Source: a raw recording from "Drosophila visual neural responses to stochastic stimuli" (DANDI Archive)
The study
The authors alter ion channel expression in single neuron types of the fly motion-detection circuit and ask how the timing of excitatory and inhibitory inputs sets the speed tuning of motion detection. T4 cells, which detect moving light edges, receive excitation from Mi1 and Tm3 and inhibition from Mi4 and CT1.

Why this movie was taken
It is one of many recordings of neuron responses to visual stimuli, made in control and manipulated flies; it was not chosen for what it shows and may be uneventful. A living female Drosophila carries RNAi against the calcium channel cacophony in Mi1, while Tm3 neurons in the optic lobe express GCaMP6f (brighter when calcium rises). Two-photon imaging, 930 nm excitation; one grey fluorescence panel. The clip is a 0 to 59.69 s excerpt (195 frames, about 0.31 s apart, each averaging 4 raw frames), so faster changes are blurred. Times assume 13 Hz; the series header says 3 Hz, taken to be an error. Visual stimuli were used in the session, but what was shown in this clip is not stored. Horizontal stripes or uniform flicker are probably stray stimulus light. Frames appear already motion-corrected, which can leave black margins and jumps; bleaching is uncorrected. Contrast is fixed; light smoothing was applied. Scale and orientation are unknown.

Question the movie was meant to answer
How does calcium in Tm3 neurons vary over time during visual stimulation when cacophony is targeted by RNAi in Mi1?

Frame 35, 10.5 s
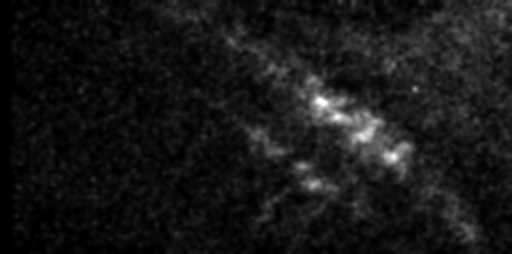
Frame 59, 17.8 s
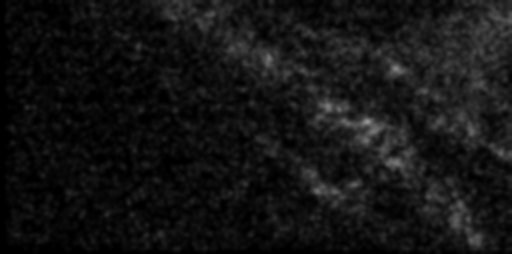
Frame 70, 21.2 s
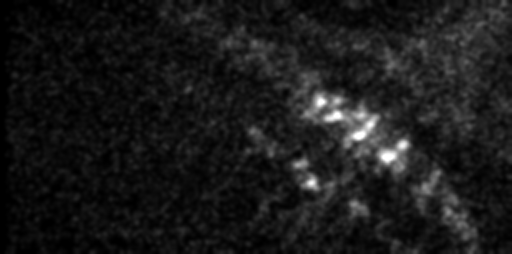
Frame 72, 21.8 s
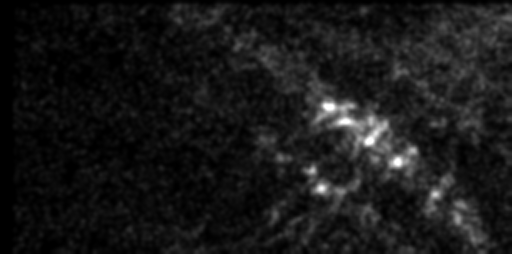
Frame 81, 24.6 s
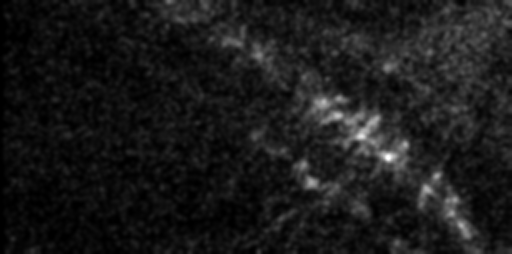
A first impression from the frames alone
Every quiet period contains a weak Tm3 burst, first appearing about 1-2 s after the strong episode ends. Seen: weak bursts follow all six strong episodes, near 8.6, 18.5, 28.9, 37.8, 48.0 (with a second at 49.5) and 59.1-59.4 s. Taking my approximate episode ends (6.8, 17, 27, 36.3, 46.8, 57 s), the first burst in each gap comes about 1.2-2.1 s after the end. My notes called these bursts irregular, but their phase looks fairly constant. Inference: they could be rebound after depolarization or release from inhibition, a response to an unrecorded stimulus element such as the return of a uniform screen, altered recurrent input because Mi1 output is weakened, or self-motion such as retinal movement across a static screen. A spontaneous source would not be expected to keep this phase. Six gaps and hand-read end times are weak statistics, and the 18.5 s burst is small.

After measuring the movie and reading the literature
Fly visual neurons flicker irregularly between stimulus episodes
In all six quiet gaps of this one fly's movie, small groups of motion-pathway neurons really do brighten briefly, but we found no fixed delay after each bout of strong activity, and what causes the flickers is untested.

The tests that would settle the cause cannot be run: there is no stimulus log, eye tracking or focus marker, and this is one minute of one fly.

Tm3 cells here alternate between strong activity and quiet. Stray-light stripes follow a 10.2 s cycle with about 5 s of quiet; that a steady screen was shown then is inferred.

Brief Tm3 events occur in 6 of 6 quiet gaps. They exceed photon noise (split-half r = 0.995) and appear in both the main layer and the second strip (r = 0.90), with matched positions correlating best in 3 of 3 pairs. Three of 12 reach 72-82% of episode amplitude, so not all are weak. In-plane motion does not explain them; a focus change was not measured, though flat neighbours beside bright clusters argue against it.

The constant phase is not supported. Clear bursts come 2.0-3.4 s into the gap, and aligning five gaps gives no more agreement than random shifting (p = 0.64), while the same test recovers onset and offset. Against me, one of 25 plausible cycle fits gives p = 0.03 and one of 12 clusters p = 0.016, both uncorrected, and jitter of 0.5 s or more would often be missed. A burst in every gap is expected by chance 10-39% of the time.

Patterns differ between bursts (mean r = 0.12 over 8, although some pairs reach 0.86), unlike a stereotyped rebound. Background does rise at bursts (p = 0.002). In episodes background leads Tm3 by a frame; in quiet it does not, and the relation grows towards the arbor, which favours scattered fluorescence over a light change. A small light change remains possible.

Processing could affect this. Averaging four frames (0.31 s) blurs latencies and hides faster events; the single plane cannot exclude focus shifts; the excerpt supplies only six gaps. None readily produces column-matched events in two layers, but averaging and excerpting limit the phase test.

The best account, at about 0.7, is irregular local activity not locked within 0.3 s; whether ongoing or from eye movements is untested. The nearest opened paper shows retinal saccades activating other fly neurons, weakly under uniform light.

Irregular events recur in 2 of 3 comparable movies, a CacRNAi and a NaChBac fly, and not as pooled peaks in the one control. Since the NaChBac fly lacks Mi1 RNAi, no Mi1 effect is claimed. Two further movies lack the cycle. The source paper could not be opened.

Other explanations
1. Rebound or release from inhibition. Needs a stable delay, and intracellular or longer recordings, which are not available. For: bursts do follow every episode; one of 25 fits aligns. Against: clear-burst latencies 2.0-3.4 s, p = 0.64, dissimilar patterns. About 0.08.
2. Unrecorded stimulus element. Needs the stimulus log, which is not stored. For: small background rise at bursts (p = 0.002). Against: no leading background change in quiet, and growth towards the arbor; a uniform screen returning once should act at one delay. A small or local patch is not excluded. About 0.12.
3. Weakened Mi1 output alters recurrent input. Needs matched controls. For: 2 of 2 usable CacRNAi movies exceed 1 of 1 control (0.33 and 0.13/s against 0/s at half episode amplitude). Against: the NaChBac fly, without Mi1 RNAi, scores 0.42/s; by absolute dF/F the order is 0.27, 0.17, 0.12 (NaChBac) and 0.04/s (control); session part, depth and brightness differ. About 0.10 as contributor.
4. Retinal or self-movement over static contrast. Needs eye tracking. Kind known (PMC10103069); little response is expected over a uniform screen. Part of the best explanation; about 0.3 within it.
5. Brain motion, focus or noise. In-plane shift uncorrelated (r = 0.14; frame-to-frame -0.17); frame 124 has c2 +1.67 and c4 +0.07 dF/F. Focus could not be tested. About 0.06 as sole cause.

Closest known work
Nearest paper opened: PMC10103069 (passages read), fly retinal muscles. Same: spontaneous retinal saccades with a stationary scene, and saccades under 1 degree activate visual neurons. Differs: patch clamp of HS/VS cells, weak opposite-sign response in darkness or uniform light, no Tm3. Left as new: only the description of irregular column-local Tm3 events between episodes, in three flies, with cause unknown.
PMC13211874 (opened, passages read), C2/C3 feedback. Same: GCaMP6f imaging of medulla neurons of the motion circuit, grey interleaves used as baseline, return to baseline at light offset. Differs: Mi1/C2/C3 averages; no quiet-period bursts in the passages read.
PMC3012687 (not opened), intrinsic activity in the fly brain. Same: ongoing activity. Differs: field potentials and multiunit output in behaving flies.
PMC7728401 (not opened), separating evoked and spontaneous calcium activity, in zebrafish and mouse.
PMC9474608 (source paper): could not be opened.

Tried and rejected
In-plane motion as cause: r = 0.14 and -0.17; stripe strength: r = 0.08. My first statement that background is flat at bursts: withdrawn, it rises (p = 0.002), best read as scattered fluorescence. Per-cluster alignment: 11 of 12 not significant, l1 p = 0.016 uncorrected. Cycle-fit sensitivity: 24 of 25 not significant. Aligned quiet signal in the control: a decay tail. Clustering of latencies near 2.0 and 3.3 s was noticed afterwards, not tested and not claimed. Cannot be run: focus marker, stimulus alignment, eye tracking, the rest of the recording. First registration script failed on a software argument; ten searches are spent.

